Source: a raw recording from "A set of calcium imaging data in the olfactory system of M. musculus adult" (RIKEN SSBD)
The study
Two-photon GCaMP imaging in living adult mice, of olfactory sensory neurons and of mitral/tufted cell dendrites in olfactory bulb glomeruli, under controlled nasal airflow. Trials vary airflow rate, odor, dilution, and periodic versus continuous airflow.

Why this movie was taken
It is one trial of many, not chosen for what it shows. The mouse is tracheotomized; GCaMP3 reports calcium in mitral/tufted cells (dendrites in glomeruli, inferred). The odor, 'Hex' (hexanoic acid or hexanal) at 1:100, is inferred from the file label. Exposure lasts 12 s; onset near 55 s is inferred, not recorded. Artificial sniffing is about one cycle per 0.6 s (inferred). Both panels show the same 429 x 24 µm strip, 0.66 µm per pixel. Top: fluorescence (gray, lightly smoothed). Bottom: dF/F against the 48-53 s mean, 4 µm blur: black no change, red +30%, yellow +80%, white +150% or more, blue -25%, cyan -50%. The 264 frames, 0.106 s apart, each average 3 scans and cover 48.0-75.8 s of an 81 s recording. Motion, bleaching and detector offset are uncorrected; strong changes can clip.

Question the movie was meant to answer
Does calcium in this strip change around odor exposure, where and when, and does any signal follow the sniff cycle?

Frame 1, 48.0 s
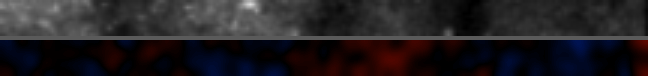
The strip probably crosses several glomeruli of the olfactory bulb, where sensory axons sharing one odorant receptor type excite the apical dendritic tufts of mitral and tufted cells. GCaMP3 in those dendrites brightens when synaptic drive and spikes let calcium in, so each glomerulus reports its own receptor channel. Periglomerular and short-axon cells, unlabelled here, shape this input and can inhibit it. Because the mouse breathes through a tracheotomy, nasal airflow is set by the experimenter. Each artificial inhalation can carry odor to the epithelium, and airflow alone can excite some sensory neurons mechanically. The trial asks which dendrites respond to the odor, and whether their calcium follows the roughly 0.6 s sniff cycle.

The dendrites are now at rest with respect to odor, about 7 s before its inferred onset. Resting GCaMP3 fluorescence outlines two brighter, mottled stretches of neuropil, plausibly glomerular tufts, separated by dimmer tissue that may be interglomerular space or weakly labelled dendrites. Calcium departs only modestly from baseline: slightly high in the dim tissue beside the second bright stretch, slightly low in patches elsewhere. These could be spontaneous or airflow-driven activity, but photon noise weighs most in dim tissue, and one frame cannot show rhythm.

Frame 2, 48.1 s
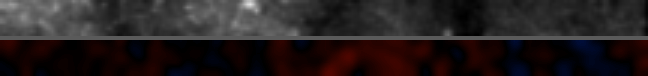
The mitral/tufted dendrites remain at pre-odor rest, with no clear calcium event over this tenth of a second. The dim tissue beside the second bright stretch stays slightly above baseline, well under +30%, and the elevation now reaches a little closer to that stretch. Because it persists in roughly the same place for two frames, it is less likely to be photon noise alone. It could be a weak calcium elevation left by spontaneous or airflow-driven input, since GCaMP3 typically takes several hundred milliseconds to decay, but a small shift of the tissue could look the same.

The below-baseline patches in the two bright stretches have mostly faded to near or slightly above baseline, while some remain in the dimmer tissue farther along. Such small, scattered reversals look more like noise than inhibition being lifted. Two frames cover only about a sixth of a sniff cycle, so they cannot show a rhythm.

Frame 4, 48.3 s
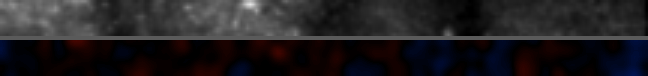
The mitral/tufted dendrites are still at pre-odor rest, and the weak elevation in the dim tissue beside the second bright stretch has largely gone. Most of the strip sat slightly above baseline until about 48.2 s. Within the next tenth of a second, much of the dim tissue farther along dropped slightly below it, while the two bright stretches stayed patchy and close to baseline.

A drop this quick is hard to explain by calcium clearance alone, because GCaMP3 usually decays over several hundred milliseconds. This weakens my earlier suggestion of a lingering calcium elevation. A small change shared by tissue on both sides of the bright stretches more probably reflects slight axial movement, for example from pulse, or a fluctuation in signal level, with photon noise on top. Real inhibition need not be invoked. The frames so far cover only about half a sniff cycle, so airflow-locked activity remains untested.

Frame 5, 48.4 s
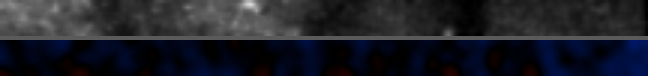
The mitral/tufted dendrites show no local response. Instead, nearly the whole strip now sits slightly below its pre-odor mean, mostly by much less than 25%. The slight dip that began in the dim tissue has spread into both bright stretches, leaving only small, weak elevations, mainly along one long edge. The resting pattern of the neuropil is otherwise unchanged.

Glomeruli driven by different receptors usually differ in the size and timing of their activity, so a dip shared by bright and dim tissue points first to slight axial movement or a signal-level fluctuation. The drop is deepest at the far end, where fluorescence is low and small shifts weigh most. A shared trough between inhalations, as airflow-driven calcium clears, is also possible because out-of-focus neuropil could spread it across the strip. If so, the signal should rise and dip again about every 0.6 s, but the frames do not yet span a full cycle.

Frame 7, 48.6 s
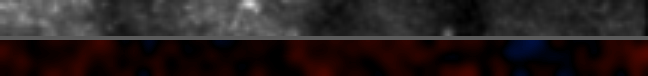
The mitral/tufted dendrites are still at pre-odor rest, but most of the strip has swung from slightly below its mean to slightly above it, by well under 30%, within about 0.2 s. The dim tissue on either side of the second bright stretch recovered first, patchily. The first bright stretch and the far end followed about a tenth of a second later, leaving a low patch in the far dim tissue.

The strip has now gone high, low and high again in roughly 0.6 s, as it would if each inhalation mechanically excited sensory neurons and briefly loaded the dendrites with calcium. GCaMP3 can rise this fast, but the equally quick fall before it fits calcium clearance less well, and bright and dim tissue swung together. Slight brain movement from pulse or from the mouse's own tracheal breathing, or signal fluctuation, therefore remains at least as likely. One swing cannot establish a rhythm.

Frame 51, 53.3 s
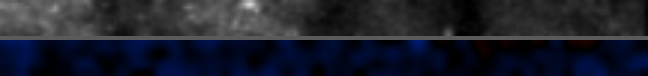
The mitral/tufted dendrites are still at pre-odor rest, under 2 s before the inferred odor onset, and the neuropil keeps the same resting pattern. One larger event came and went. The outer part of the first bright stretch rose to about +10% at 48.7-48.9 s and was back near baseline by about 49.1 s, perhaps from spontaneous input to that glomerulus.

Otherwise the whole strip has risen and fallen by only about 2-4%, roughly every 0.6 s since 48 s, and it now sits in a trough. The fluctuation recurs too regularly over about eight cycles to be photon noise, and its period is close to the inferred sniff period. The dim tissue beside the second bright stretch tends to lead by about 0.1 s. In the last cycle it rose at 52.8-52.9 s, the far tissue and first bright stretch followed at 53.0 s, and the second bright stretch stayed near baseline. The neuropil does not slide sideways in step with this rhythm. Together with the uneven timing, that makes weak airflow-driven input to some dendrites more plausible than before. Slight axial movement from tracheal breathing remains a strong alternative, since the far end swings most and the dip is shared by nearly all the tissue.

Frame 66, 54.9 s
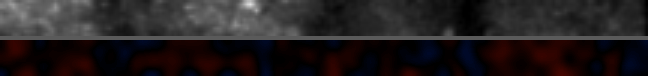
The mitral/tufted dendrites have reached the inferred odor onset with no recognizable odor response. Most of the strip is slightly above baseline, but by well under 30%, as in earlier upswings, and the resting neuropil pattern is unchanged. If odor is just arriving, it must still dissolve in nasal mucus and drive sensory neurons through their second-messenger cascade before the dendrites respond.

The upswing continues the small fluctuation. The strip was partly elevated at 54.2 s, low at 54.3-54.6 s, broadly elevated by 54.8 s, and is now falling back at the far end. With the earlier rise near 53 s, these peaks fit a period of about 0.6 s, making a sniff-rate rhythm more likely than random noise. The dim tissue beside the second bright stretch again rose early and the far tissue later, but this time parts of the second bright stretch joined in. Weak airflow-driven calcium could do this. Movement from tracheal breathing could too, if its rate is similar.

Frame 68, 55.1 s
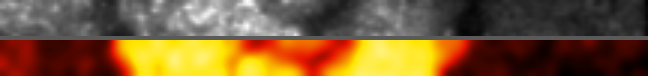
Two groups of mitral/tufted dendrites have begun a strong response, almost certainly to the odor. Within about 0.2 s, calcium signal rises to roughly +25-45% and then about +80-100% in two territories. One joins the near half of the second bright stretch to the dim tissue before it; the other is the dim tissue beyond that stretch, slightly ahead at first. Between them lies a band that includes the far half of the second bright stretch and rises only to about +35-65%. The first bright stretch and far end remain below +30%. Such sharp edges around unmoved neuropil rule out brain movement as the main cause.

Each strong territory is roughly 65-75 µm across, as expected of a glomerulus. Sensory axons there are probably releasing glutamate, with external tufted cells and electrical coupling between sister dendrites recruiting the whole tuft together. Resting brightness is therefore a poor guide to glomerular borders: one bright stretch is split between a strong tuft and the band, and dim tissue I suggested might be interglomerular is largely glomerular. The band could be a third, less driven glomerulus or the blurred margins of its neighbours. Because transduction takes time, odor probably reached the epithelium slightly before this rise, and whether the response follows sniffing is still unknown.

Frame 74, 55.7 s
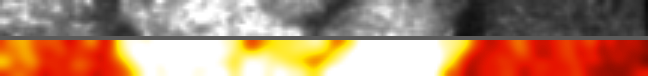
The two strongly driven tufts keep loading calcium but now follow different time courses. Both reach about +140-150% or more by 55.3 s. The tuft that includes the near half of the second bright stretch then sags to about +110-120% by 55.5 s and climbs again from 55.6 s. That second climb begins about 0.6 s after the first, so a second inhalation probably delivered another pulse of odor-driven glutamate release. The partial sag fits GCaMP3 decay between pulses, perhaps sharpened by periglomerular inhibition. Two pulses make sniff-locking plausible, not proven. In the tuft beyond the band the dF/F scale clips, but its fluorescence keeps climbing to the equivalent of about +190-200% by 55.6 s without a comparable sag. Its input is probably more sustained at first, or its indicator is nearer saturation.

The first bright stretch shows a weaker version of the same rise, sag and rise, peaking near +40-50%, which suggests a less sensitive receptor channel or scattered light from its neighbour. The far tissue instead climbs steadily to about +30% without a sag, perhaps from slower, weaker input, though out-of-focus fluorescence weighs heavily in such dim tissue.

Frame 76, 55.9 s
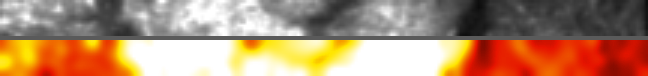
Both strongly driven tufts hold their calcium load through the second pulse, staying mostly at or above +150%. Glutamate release is probably still nearly matching calcium clearance, and GCaMP3's slow decay would smooth what remains. The dF/F scale clips, but the underlying fluorescence of the tuft beyond the band has already begun to slip, from the equivalent of almost +200% to about +185-190%. The band between the tufts still responds less.

The first bright stretch keeps rising to about +50-80% at its outer end by 55.8 s, then holds. This exceeds its first peak, so the second pulse probably summed with calcium left from the first. Because the outer end, farthest from the strong tufts, responds most, scattered light is now a poorer explanation than I suggested, and a separate, more weakly driven glomerulus is more likely.

The far tissue is still creeping up, at around +35-40%. The very dim gap before it slips to about +20-25%, but its few photons and uncorrected detector offset make inhibition an unsafe reading.

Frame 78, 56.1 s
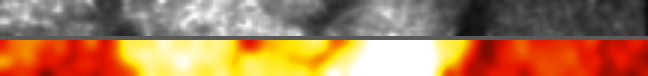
The mitral/tufted dendrites are now between pulses, clearing calcium faster than new input supplies it. The tuft that includes the near half of the second bright stretch falls from at least +150% to about +110-130% over 0.2 s. The band beside it also weakens, and the first bright stretch drops from about +50-80% at its outer end to roughly +35-50%. This second sag comes about 0.6 s after the first, strengthening the case for sniff-locked input, although two cycles are still few. Sensory axons are probably releasing less glutamate as the inhaled odor pulse passes. GCaMP3 decay can account for the fall, so added inhibition is possible but not required.

The tuft beyond the band sags with it. Its core still clips, but the clipped area shrinks on the side facing the band, and its underlying fluorescence falls from the equivalent of about +185% to +165-170%. The far tissue instead stays near +35-40%, again without a clear sag, consistent with slower or scattered signal there.

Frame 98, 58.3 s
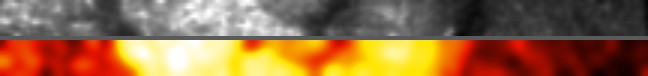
Both strongly driven tufts have passed from early, near-continuous calcium loading into a weaker response that follows the sniff cycle. The tuft beyond the band declines most, from at least +150% even in a trough to about +100-120% at peaks. No longer clipped, it visibly sags to about +80-100% at 57.9 s and partly recovers. The tuft on the second bright stretch still reaches roughly +140-150% at 57.6 and 58.3 s, but its trough deepens to about +80-100%. That trough falls three 0.6 s periods after the one at 56.1 s, so sniff-locking is now well supported.

Sensory neurons probably adapt as calcium feedback desensitizes transduction, while GABA or dopamine from local interneurons may curb glutamate release. Unequal decline in neighbouring tufts argues against bleaching or falling odor supply alone. The first bright stretch slips to about +20-35% and the far tissue to about +10-20%, where weaker input, less scattered light or both could be responsible.

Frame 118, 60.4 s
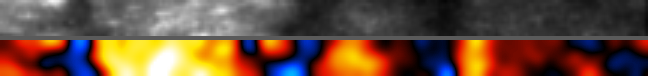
The two driven tufts kept following the sniff cycle until about 60.1 s, when the brain moved under the objective. Their trough at 59.7 s falls three 0.6 s periods after the one at 57.9 s, reinforcing sniff-locking. By the next peak, the second bright stretch reloads to about +140-150%, while the tuft beyond it reaches only about +80% at its core, with a trough of +35-50%. This further divergence is consistent with adaptation or presynaptic inhibition specific to each glomerulus.

From 60.2 s the dark gaps and bright neuropil slide together by roughly 10-20 µm toward the first bright stretch, and fine texture changes, suggesting some axial movement too. A twitch or forceful breath is a plausible cause. The below-baseline patches appear where dim gaps now cover formerly brighter tissue, and the new band of apparent increase where far tissue replaces a gap. Neither is evidence of inhibition or excitation. The tufts probably remain active, but their calcium levels can no longer be read reliably.

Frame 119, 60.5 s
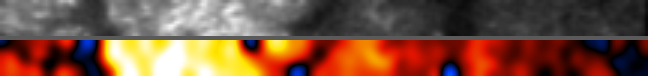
The brain is settling back toward its earlier position, so most of this change comes from tissue returning to place rather than from new dendritic activity. The dim gaps and the bright neuropil slide back together by roughly 10 µm in a tenth of a second. Most of the below-baseline patches shrink, and the tissue at the outer edge of the weaker tuft goes from slightly below baseline to about +15-25%. A reversal this quick fits a brief twitch or forceful breath, and supports reading those patches as displacement rather than inhibition.

The tuft on the second bright stretch is again largely at +100-150%, clipping in places, so its dendrites clearly remain loaded with calcium. The tuft beyond it reaches only about +40-55%, in keeping with its earlier decline. By the 0.6 s rhythm an inhalation pulse should be building about now and may add to the gain in the stronger tuft. However, small patches at the gap edges show that realignment is incomplete, so sniff-driven loading cannot be separated from the return movement.

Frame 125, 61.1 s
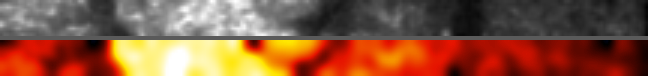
The mitral/tufted dendrites are still being driven cycle by cycle, and with the brain nearly realigned their rhythm can be read again. The tuft on the near half of the second bright stretch peaks near +130-150% at 60.6-60.7 s, clipping in places, falls to about +80-90% by 60.9-61.0 s, then reloads to about +120-140% at 61.1 s. That trough comes two 0.6 s periods after the one at 59.7 s, so the twitch did not reset the rhythm, as expected if artificial airflow sets it. Part of the gain at 60.5 s was therefore probably sniff-driven loading.

The tuft beyond the band follows more weakly, from about +60-80% at its core to +40-50%. It bottoms out at 61.0 s, just after the stronger tuft, and has regained only about half of that loss so far. Dendrites at the far edge of the second bright stretch swing proportionally more than the strong tuft, from about +80% to +35-40% and back to about +65%, perhaps because less calcium carries over between pulses there, although residual realignment could add to the change.

The below-baseline patches have almost vanished as the gaps crept back, supporting displacement over inhibition.

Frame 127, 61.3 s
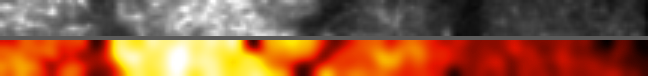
The more weakly driven dendrites of the first bright stretch now take up their share of the current sniff pulse, just after the strong tuft has finished loading. Calcium signal in the first stretch climbs from roughly +10-30% to +35-55%. Most of the gain comes by 61.2 s, after which its outer end holds while dendrites nearer the gap keep rising. The tuft on the second bright stretch meanwhile plateaus at about +120-150% and starts to slip along its far side.

This lag, about 0.1 s, further weakens scattered light as the main source, since scatter should rise and fall with the strong tuft. A less sensitive receptor channel probably needs longer to bring its dendrites to threshold, although residual realignment after the twitch could add to the gain.

The tuft beyond the band completes its small recovery, to about +60-70% at its core by 61.2 s, then starts to slip as the strong tuft does. The far tissue barely changes, so this pulse is not shared equally across the strip.

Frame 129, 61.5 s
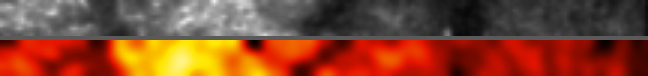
The driven dendrites are clearing calcium as this sniff pulse ends. The tuft on the second bright stretch falls from about +110-150% to +70-105%, its flanks first and its core last. The tuft beyond it slips from about +50-65% to +35-45%, and the first bright stretch from about +35-55% to +25-35%. The dim gaps stay in place, so this fall is mainly calcium, not displacement. It arrives about 0.6 s after the trough at 60.9-61.0 s, adding another cycle at the sniff rate.

Sensory axons are probably releasing less glutamate between inhalations. Losing about a third of the signal in 0.2 s fits GCaMP3 decay without requiring extra inhibition. The first stretch falls as steeply as the strong tuft but had held its peak for about a tenth of a second after that tuft began to slip. Its lag therefore shows in both the rise and the start of the fall, which scattered light would not produce. The far tissue stays near +15-25%, showing little of this pulse.

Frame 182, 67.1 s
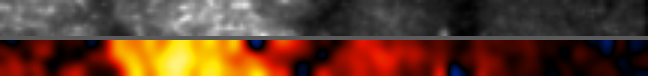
The two driven tufts still load with calcium on each sniff after nearly 12 s of inferred odor, while the weak response elsewhere has largely faded. The brain jerked once more at 63.5-63.8 s, sliding about 15 µm toward the first bright stretch and settling 3-4 µm short of its old place. The apparent gains, losses and gap-edge spots around then are displacement, and again the calcium rhythm was not reset.

The tuft on the second bright stretch still peaks at about +120%, and +150% at its core, at 66.6 s, then falls to roughly +50-85% by 67.0 s. The tuft beyond it has stopped declining and even gained a little: its average peaks rise from about +45-50% before the jerk to +60-65% after 65.4 s. That could be adaptation coming into balance with renewed input, or the start of relief from suppression. Its peaks now lag the strong tuft by several hundredths of a second, where earlier they coincided.

The first bright stretch peaks near +30-35% in its brighter patches at 66.7-66.8 s, about 0.1 s after the strong tuft, which supports its slower drive and argues further against scatter. The far tissue has dropped from about +15-25% to near or slightly below baseline without a clear sniff rhythm. Fading input, bleaching or incomplete realignment could each explain that.

Odor should be ending about now. The trough at 67.0 s arrives on schedule, and one weak upswing cannot yet show an offset.

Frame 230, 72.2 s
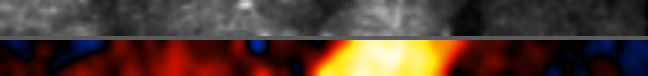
The two driven tufts have traded places about 5 s after the inferred odor offset. Dendrites on the second bright stretch gave one last, weakened pulse at 67.1-67.2 s (about +75%) and fell to about +30% by 67.7 s, as expected once odor-driven glutamate release wanes. Only small sniff-timed swings of about +10-25% remain there. The tuft beyond them skipped its pulse at that sniff and sank to about +8% at 67.6 s. It then jumped to +73% by 67.9 s and grew over the next few sniffs to plateau at averages of +130-140%, at least +150% at its core, from 69.0 to about 72 s. Its neuropil brightens between unmoved gaps, so this is calcium rather than displacement.

The rebound follows the sniff cycle, most recently peaking at 71.5 and 72.1 s with a trough of about +75% near 71.8 s, so inhalation still drives it, perhaps carrying residual odor. One guess is a very sensitive receptor channel: strong odor may have pushed its sensory neurons into depolarization block, a limit proposed for these cells at high concentration [PMC6045664], and spiking returned as concentration fell. Release from inhibition is an alternative, although glutamate imaging in mouse glomeruli found that suppressed mitral/tufted calcium nearly always came with reduced glutamate signal [PMC8059884], which favours a loss of input. Either way, the earlier decline was probably a reversible suppression, not simple adaptation.

As the odor ended, the far tissue gave a single brief rise, to about +20-28% at 67.3-67.5 s, gone by 67.8 s. It spread over roughly 65 µm and began before the brain crept about 2 µm back toward place, so it may be a short off-type or last-sniff response of another glomerulus, though axial movement could contribute. The first bright stretch gave a last clear pulse at about the same moment and then faded toward baseline.

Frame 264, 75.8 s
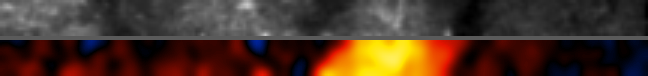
The tuft beyond the band is still driven by each sniff more than 8 s after the inferred odor offset, though less strongly than at its rebound. Its peaks fell from an average of about +130% near 72.1 s to about +95% by 73.9 s, and have since held at roughly +90-100% (+100-120% at the core). Calcium sags to about +50-60% by 75.4-75.5 s, jumps within about 0.2 s, and is already slipping at 75.8 s. This fast rise and slower fall fit a burst of glutamate release followed by GCaMP3 decay.

Airflow alone drove nothing this large before odor, so residual odor leaving the mucus or tubing probably still activates a sensitive receptor channel. The levelling-off suggests that this residue clears slowly. Either depolarization block or inhibition could have masked that drive earlier; this movie cannot separate them.

Dendrites on the second bright stretch stay near baseline to about +15%, consistent with a less sensitive channel that needs higher concentrations. The far end's flicker is only a few percent and carries no clear response.

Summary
Sensory axons sharing one receptor type excite mitral/tufted dendrites within a glomerulus, so each tuft's GCaMP3 signal probably reports one receptor channel, shaped by local interneurons. From 48.0 to about 54.9 s these dendrites stayed near baseline, with a small fluctuation of about 2-4% every 0.6 s and one +10% rise in the first bright stretch at 48.7-48.9 s. Around 55.0-55.3 s, two tufts loaded with calcium to about +150% or more: one on the near half of the second bright stretch, one in the dim tissue beyond it. The band between them, the first bright stretch and the far tissue responded more weakly. Calcium then rose and fell about every 0.6 s, probably as each inhalation renewed glutamate release. The tuft on the second bright stretch kept strong peaks until 66.6 s, but the tuft beyond it declined to average peaks of about +45-50%, recovering slightly to +60-65% after 65.4 s. Brief brain displacements of about 15-18 µm disturbed readings at 60.2-60.6 and 63.5-63.8 s. From 67.1 s the second bright stretch lost most of its signal, and the far tissue rose once, briefly, at 67.3-67.5 s. The tuft beyond the band fell nearly to baseline at 67.6 s, then rebounded to averages of +130-140% (at least +150% at its core) from 69 to 72 s. It was still pulsing at about +90-100% from 73.9 to 75.7 s.

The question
The movie answers clearly for the two strong tufts and partly for the rest. Calcium changes around the inferred odor exposure: 48.0 and 53.3 s show rest, while 55.1 and 56.1 s show strong, sharply bounded responses. One tuft falls soon after the inferred offset near 67 s, whereas the other rebounds from 67.7 s, plateaus at 69-72 s and remains active at 75.8 s. Both follow a cycle of about 0.60 s that neither displacement reset, as the repeated troughs (56.1, 57.9, 59.7, 60.9-61.0 and 67.0 s) and the kymograph's regular stripes show. The first bright stretch follows weakly, about 0.1 s late; the far tissue shows no clear rhythm during odor. Odor and sniff timing are inferred, early peaks clip in the dF/F panel, and this is one trial.

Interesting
1. The tuft beyond the band is suppressed during odor and rebounds afterward. Its sensory neurons may enter depolarization block at high concentration, a limit proposed for these cells [PMC6045664], or interneurons may recruit inhibition onto it. In mouse glomeruli, suppressed mitral/tufted calcium nearly always came with reduced glutamate signal [PMC8059884], which favours a loss of input. I am confident of the rebound, not its cause. Imaging sensory axons across dilutions, then blocking GABA receptors in the bulb, would help separate these.

2. The first bright stretch lags the strong tuft by about 0.1 s throughout odor exposure, and the suppressed tuft's lag grows from none to about 0.07 s. A less sensitive channel could reach threshold later, giving odor a timing code within each sniff. I am fairly confident of the first lag, because it repeats over many cycles, but less so of the second, which is shorter than one frame. Faster, motion-corrected imaging, averaged by sniff phase over several dilutions, would test both.

3. Before odor, a weak fluctuation recurs at roughly 0.6 s throughout, with the dim tissue beside the second bright stretch leading by about 0.1 s. Airflow may mechanically excite some sensory neurons, but axial movement from tracheal breathing could mimic this; sideways movement does not follow it. I am confident of the rhythm, not its cause. Stopping or varying clean airflow while recording breathing and a calcium-independent fluorophore would tell these apart.

